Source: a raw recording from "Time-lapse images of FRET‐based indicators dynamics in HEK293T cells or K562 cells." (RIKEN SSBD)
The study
Clustered protocadherins are cell-surface adhesion proteins involved in neuronal self-recognition. Two separately transfected live HEK293T populations were mixed and imaged 24 h later on an Olympus FV1000 confocal. Here one expresses mouse protocadherin γB2 with the FRET donor mTurquoise2 in EC1, the other γB2 with the acceptor Venus in EC5; both lack the intracellular domain and have optimized linkers.

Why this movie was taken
It is one of a set of one-minute close-ups of donor-acceptor contacts, made to compare original with optimized linkers and matched with mismatched protocadherin pairs; this is a matched pair. Top, cyan: donor (405 nm excitation). Bottom, yellow: Venus excited directly at 515 nm, not a FRET channel. Both show the same 27.6 x 7.2 µm field, one plane, 60x. 60 frames, about 1.04 s apart, 0 to 61.3 s. Between frames 10 (9.3 s) and 11 (10.4 s), a full-power 515 nm pulse was aimed at an undrawn 2.8 µm circle, about 32% from the left and 60% from the top of each panel. In this assay donor brightening there would indicate FRET. Lightly smoothed, enlarged 3x, fixed contrast per channel, no drift or fading correction; the brightest donor pixels saturate.

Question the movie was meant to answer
Does donor or acceptor signal at the contact change after the pulse, where, and how does it behave afterwards?

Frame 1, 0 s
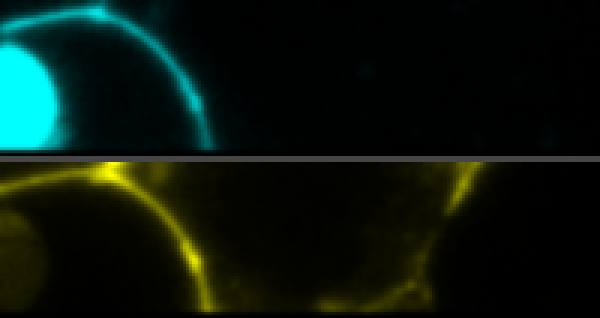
Two HEK293T cells meet here, and their protocadherin γB2 molecules are gathered along the shared border. In other structural work, clustered protocadherins bind in trans as antiparallel partners, EC1 to EC4 and EC2 to EC3, and only when the isoforms match. A bound pair should therefore bring mTurquoise2 in EC1 of one cell near Venus in EC5 of its partner, letting Venus drain donor energy. Destroying Venus locally at about 10 s tests this: if FRET is occurring, mTurquoise2 should brighten there.

Before the pulse, both proteins trace the same curved contact, with Venus densest at the junction where it bends and at a short patch on its flank, close to the bleach target; mTurquoise2 is also somewhat stronger at both. This fits trans-bound γB2 accumulating at the contact, but overlap at optical resolution cannot prove binding, and folded or tilted membrane could add signal. The donor cell probably lies inside the arc, where mTurquoise2 saturates a rounded internal body, perhaps retained protein, although its identity is uncertain. The Venus cell probably lies outside: its far border carries Venus without detectable donor, giving a useful donor-free comparison. Donor brightness now is only the baseline, so FRET is still untested.

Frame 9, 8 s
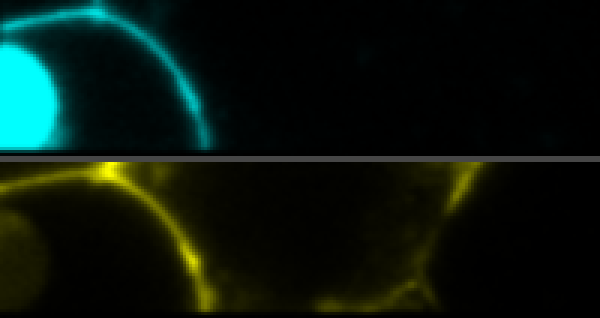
The γB2 contact is holding steady on this timescale: over 8 s the curved border, the Venus-dense junction and the flank patch keep their places, so most protein remains in a standing adhesive layer. Steady brightness cannot show whether individual molecules stay bound or are swapped one for one.

The exception is a small lobe that swells from the contact just beyond the flank patch. It appears abruptly at about 6 s, bulges toward the Venus cell and is still there at 8 s. Venus marks it most strongly, but mTurquoise2 gains a fainter bulge at the same place and moment, about half as strong relative to its own border. The lobe therefore seems to hold γB2 from both cells, as a fold of the paired contact membrane would, perhaps moving into the plane. A vesicle beside the border that carries protein from both cells is also possible, whereas a vesicle with Venus alone fits less well.

mTurquoise2 along the flank varies by only about 1%, giving a usable pre-pulse baseline. The lobe lies just outside the nominal bleach circle, although stray pulse light could still reach it. FRET is still untested.

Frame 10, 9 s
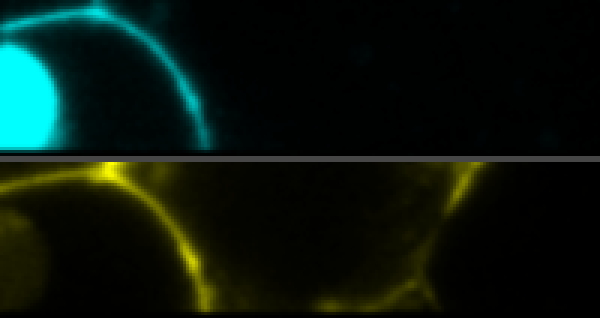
The γB2 contact shows no change beyond frame-to-frame flicker in this last look before the pulse. mTurquoise2 and Venus still follow the same curved border, with the junction and flank patch in place. The Venus-rich lobe just beyond the patch persists, slightly softer, together with its fainter mTurquoise2 counterpart. That keeps a fold of the shared contact plausible, but one second of persistence does not identify it.

The adhesive layer therefore enters the test without any clear donor rise already under way at the target. A sudden, local mTurquoise2 gain matched to Venus loss would then be hard to blame on slow accumulation or membrane drift. In other structural work, matched protocadherins link by cis and trans contacts into zipper-like arrays (PMC8901172), and γB4 without its intracellular domain forms ordered zigzag arrays between HEK293 cells (PMC11830823). Such a lattice here could slow Venus replacement after bleaching, but the steady border does not show that molecules are immobile. FRET remains untested.

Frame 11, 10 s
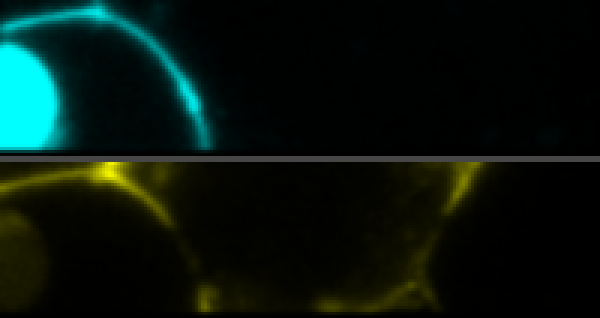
The pulse has destroyed most of the Venus on one stretch of the γB2 contact, and mTurquoise2 on the facing membrane responds at once. Venus at the target falls to about a tenth of its previous signal, while the donor border stays continuous and in place, so the adhesive layer has not come apart; its acceptors have gone dark. Along that same stretch mTurquoise2 brightens by about 30%, with no gain at the junction. This is what dequenching predicts, with an apparent FRET efficiency a little above 20%, and because donor and acceptor belong to different cells it suggests trans-paired γB2 within roughly 10 nm. One frame is not decisive: the gain must persist.

The main alternatives look weak. Strong yellow light can brighten some cyan donors directly (PMC3072413) or turn Venus into a donor-like form, but at mismatched contacts of the same set a pulse that removes a similar share of Venus raises the donor by less than 5%.

The Venus lobe beyond the patch survives but loses about a third of its signal, so pulse light reached past the nominal circle. The junction barely dims, and the edges of the gap are fairly sharp.

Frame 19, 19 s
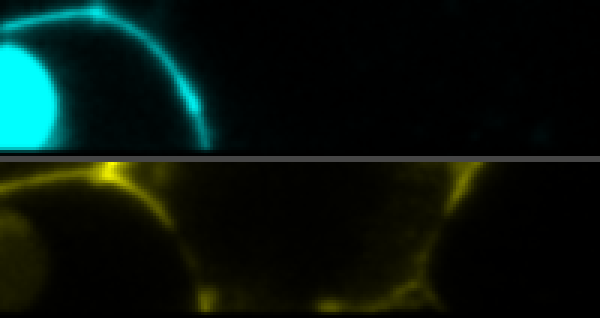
The γB2 contact is holding its post-bleach state: nine seconds on, mTurquoise2 remains 27-31% above its baseline at the target, with only flicker around the new level, while the facing Venus is still reduced to a faint trace. The donor gain therefore was not a one-frame fluctuation, and an abrupt, sustained rise matched to local acceptor loss strengthens the case for FRET across trans-paired γB2. Photoconverted Venus trapped at the same place would persist too, but mismatched contacts of the same set give hardly any donor gain, which makes that unlikely to account for a rise of this size.

The trace gains a few percent of the original Venus within 3-4 s, evenly along the gap, and then levels off. An even, quick return of this kind suggests Venus leaving a brief dark state rather than protein arriving from the edges. Otherwise the gap has hardly refilled, and its edge toward the junction stays sharp although bright Venus lies right beside it. LI-cadherin, which lacks cytoskeletal anchoring, diffuses freely at about 0.4 µm²/s and still at 0.12 µm²/s when trapped by trans binding (PMC3478510); either would already have blurred this edge by more than a micrometre. Acceptor γB2 here is moving far more slowly, and without the intracellular domain, direct anchoring through that tail cannot explain it. Binding to partners, a cis-linked lattice or crowding could. The Venus lobe beyond the patch also stays put.

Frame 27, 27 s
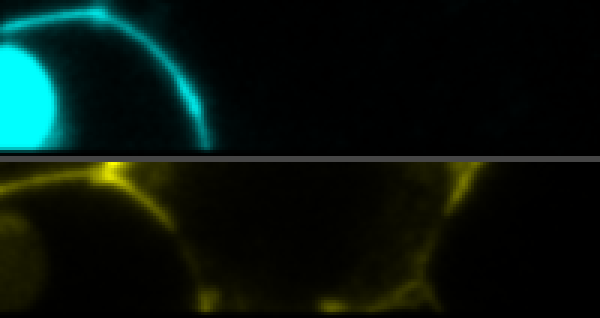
The bleached stretch of γB2 contact is still locked in its post-pulse state about 17 s after the pulse. Venus there remains a faint trace, and the bright border leading to the junction still ends abruptly instead of spreading inward. mTurquoise2 stays raised at the flank patch, varying only slightly as the contact flexes. The longer wait strengthens the case that Venus-tagged γB2 exchanges slowly here.

What slows it is less clear. Retention by trans partners would fit, but at mismatched contacts of the same set, where the donor gives almost no sign of pairing, the bleached Venus gap also stays largely dark for most of a minute. Cis association, crowding or slow membrane flow may therefore matter as much as trans binding.

Venus refilling also reports only the acceptor molecules. Donors could be swapping places while their brightness stays high, because newcomers pairing with darkened acceptors would also be unquenched.

The lobe beyond the patch varies slightly in outline but stays beside the contact, with no sign that it is feeding Venus into the gap.

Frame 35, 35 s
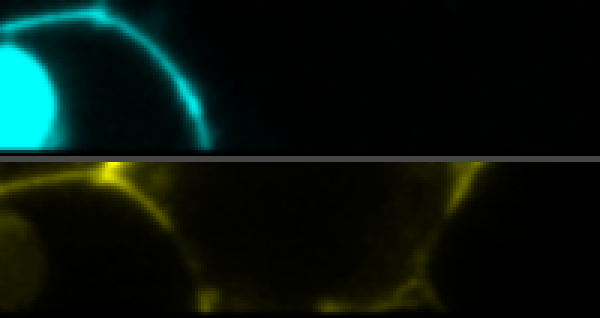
The bleached γB2 contact remains in its post-pulse state about 25 s after the pulse. mTurquoise2 stays raised at the flank patch, with only flicker in its shape and brightness, and Venus opposite it remains a faint trace with no progressive refilling from the junction side or from the lobe beyond the patch. This also bears on how Venus was lost. In other work, YFPs can enter a dark state and recover in place, sometimes helped by violet light; the whole gap would then brighten together. It is no brighter than a few seconds after the pulse, despite repeated 405 nm scans, so nearly all the missing Venus was probably destroyed, and the acceptors still paired with these donors cannot quench them.

Elsewhere in the Venus cell, a faint round body beside the junction becomes more distinct from about 30 s, while a Venus spot on the cell's near-bottom edge, well away from the contact, dims slightly. Vesicles or membrane shifting through the focal plane would explain both, and neither changes the adhesive layer.

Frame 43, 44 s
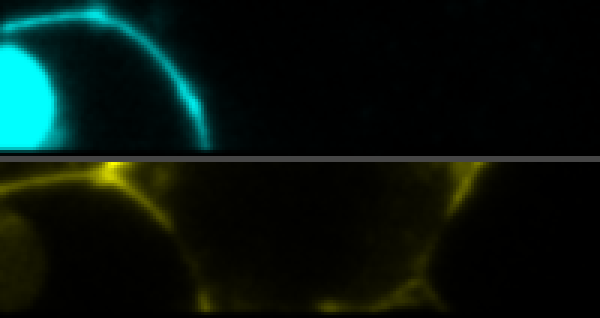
The bleached γB2 contact still has not recovered some 34 s after the pulse, while the contact just beyond it changes shape. The lobe past the flank patch is lost: it is still broad at 36 s, narrows by about 39 s, and by 44 s leaves only a slim Venus streak along the border. The fainter mTurquoise2 bulge at the same place fades in step with it. Because signal from both cells leaves together, the lobe was probably a fold of the paired contact that flattened or left the focal plane. Uptake of bound γB2 together with a piece of the neighbour's membrane would also remove both, but no departing vesicle is visible.

The lost Venus does not reappear in the gap, which remains faint with its junction-side edge still abrupt, so this material was not visibly resupplying the bleached contact. mTurquoise2 at the flank patch is unchanged since 35 s within its flicker, so renewed quenching is not indicated.

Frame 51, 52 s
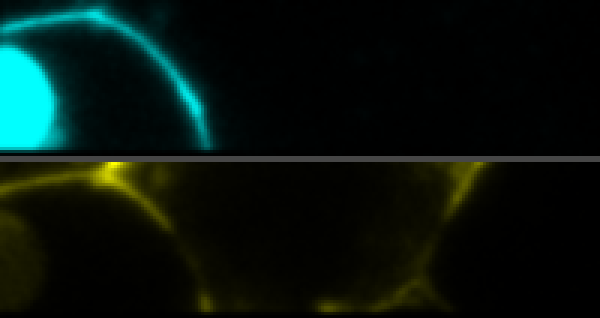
The γB2 contact does not visibly change over these eight seconds. About 42 s after the pulse, Venus through the gap is still a faint trace and the junction-side border still ends abruptly. mTurquoise2 at the flank patch flickers without a downward trend, so its donors are not finding fluorescent partners again.

The imaging scans are slowly fading Venus: unbleached borders have lost roughly a tenth of their signal since the pulse. That loss could mask a little refilling, but allowing for it the gap has gained only about 2% of its original Venus over the last half minute or so, so acceptor exchange really is slow. The residual trace is probably surviving Venus with little added. If some of those acceptors still quench, the donor gain understates the original FRET.

Beyond the patch, the slim Venus streak stays on the border and the lost lobe does not return. That fits a fold that flattened, or material that moved away, better than membrane briefly flexing through the focal plane, though its route remains unseen.

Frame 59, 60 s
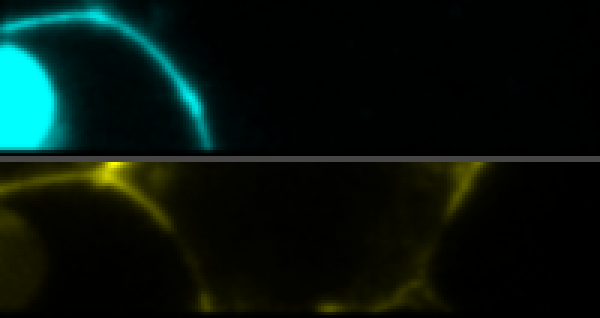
The γB2 contact ends the movie in its post-pulse state. Fifty seconds after bleaching, the Venus gap is still only a faint trace between the junction-side border and the streak beyond the patch, and mTurquoise2 at the target is still about 28% above its pre-pulse level. Elsewhere on the contact the donor has crept up by only about 4%, while Venus there has faded by about a fifth since the start, as slow acceptor loss to the scans might produce.

The donor cell's mTurquoise2-saturated internal body also shows weakly in the Venus channel. Its source is unsettled: 515 nm light barely excites mTurquoise2, so donor leakage would need 405 nm excitation during that scan, and autofluorescence is another possibility. The residual trace in the gap could be mostly surviving Venus.

Overall, acceptor loss and donor gain were abrupt, local and lasting, which favours FRET between trans-paired γB2 on opposing cells. Mismatched contacts of the same set lose a similar share of Venus with a donor gain of under 5%, so neither photoconversion nor direct donor brightening is likely to explain most of it. The missing refill shows that most acceptors exchange over more than a minute. Trans partners may retain them, but mismatched gaps also refill poorly, so pairing with this neighbour is not shown to be the cause.

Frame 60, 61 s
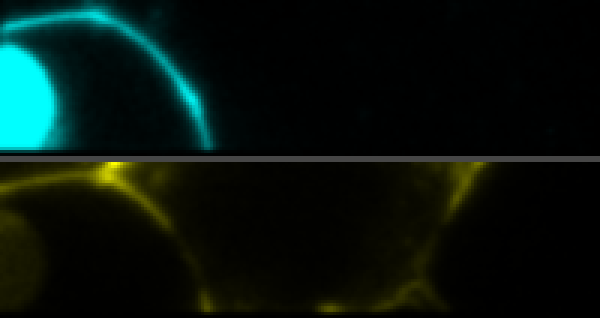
The γB2 contact does not visibly change in this last second. mTurquoise2 remains raised at the flank patch, and the facing Venus is still a faint trace between the bright junction-side border and the streak beyond the patch, no stronger than a second ago. About 51 s after the pulse, the contact is still intact and its lost acceptors have not been replaced.

This leaves the main reading unchanged: local, lasting dequenching across probably trans-paired γB2, with any contribution from photoconversion likely to be small.

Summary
Matched γB2 molecules on two HEK293T cells gather along a shared border. In other structural work, clustered protocadherins bind in trans as antiparallel partners (PMC5106212), which would bring mTurquoise2 in EC1 near Venus in EC5 of the opposing molecule. From 0 to 9.3 s both proteins trace the same stable contact, densest at the junction and a flank patch, while a Venus-rich lobe with a fainter mTurquoise2 counterpart appears just beyond the patch at about 6 s. At 10.4 s the pulse cuts Venus at the target to about a tenth, and mTurquoise2 there brightens by about 30% while the border stays continuous. This fits donors released from quenching by trans partners. Through 61 s the donor gain persists (about 28% at the end). Venus regains a few percent within 3-4 s, evenly along the gap, and then stays a faint trace; once scan fading is allowed for, only about 2% more returns, and the junction-side edge stays sharp. The lobe is lost in both channels between about 38 and 42 s.

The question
Yes. Between 9.3 and 10.4 s Venus drops by nearly 90% at the target, and mTurquoise2 rises by about 30% on the same stretch, with no step at the junction. Both changes last to the end, with about 1% donor flicker and little Venus recovery. Loss and gain that are abrupt, local and matched favour FRET between trans-paired γB2, with an apparent efficiency a little above 20%. Two other matched contacts of the set gain about 20-40%, whereas three mismatched contacts that lose a similar share of Venus gain under 5%. Photoconversion of Venus or direct brightening of the donor by yellow light, reported for other cyan proteins (PMC3072413), is therefore unlikely to explain most of the gain. Donor-only and acceptor-only bleaching would settle the remainder, and these few contacts cannot rank linkers.

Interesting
1. Venus-tagged γB2 barely refills the gap in 51 s, although bright membrane adjoins it and no intracellular domain is present to anchor it. LI-cadherin held only by trans binding still diffuses at 0.12 µm²/s (PMC3478510), which would have blurred the gap's edge by micrometres. Trans binding or a cis-linked lattice, such as the zigzag arrays of tail-less γB4 (PMC11830823), could retain it. Yet bleached gaps at mismatched contacts of the set also regain at most about a tenth of their Venus, so pairing with the neighbour may not be the main brake; cis association or crowding could be. I am fairly sure of the slow refilling, much less of its cause. Bleaching contact and free membrane in the same cell, with trans- or cis-interface mutants, would test this.

2. The lobe appears at about 6 s and is gone by about 42 s, leaving a slim streak on the border. Because mTurquoise2 comes and goes with Venus, it was probably a fold of the paired contact; uptake of γB2 together with the neighbour's membrane is an alternative I cannot exclude. Fast z-stacks with a membrane dye and an endocytic marker, with and without a dynamin inhibitor, would help.

3. The donor cell's mTurquoise2-saturated body is faintly visible in the Venus channel before the pulse. It may hold retained γB2, while its Venus-channel signal could be autofluorescence, leakage or Venus taken from the neighbour. Confidence is low. ER and lysosome markers and donor cells cultured alone would separate these.

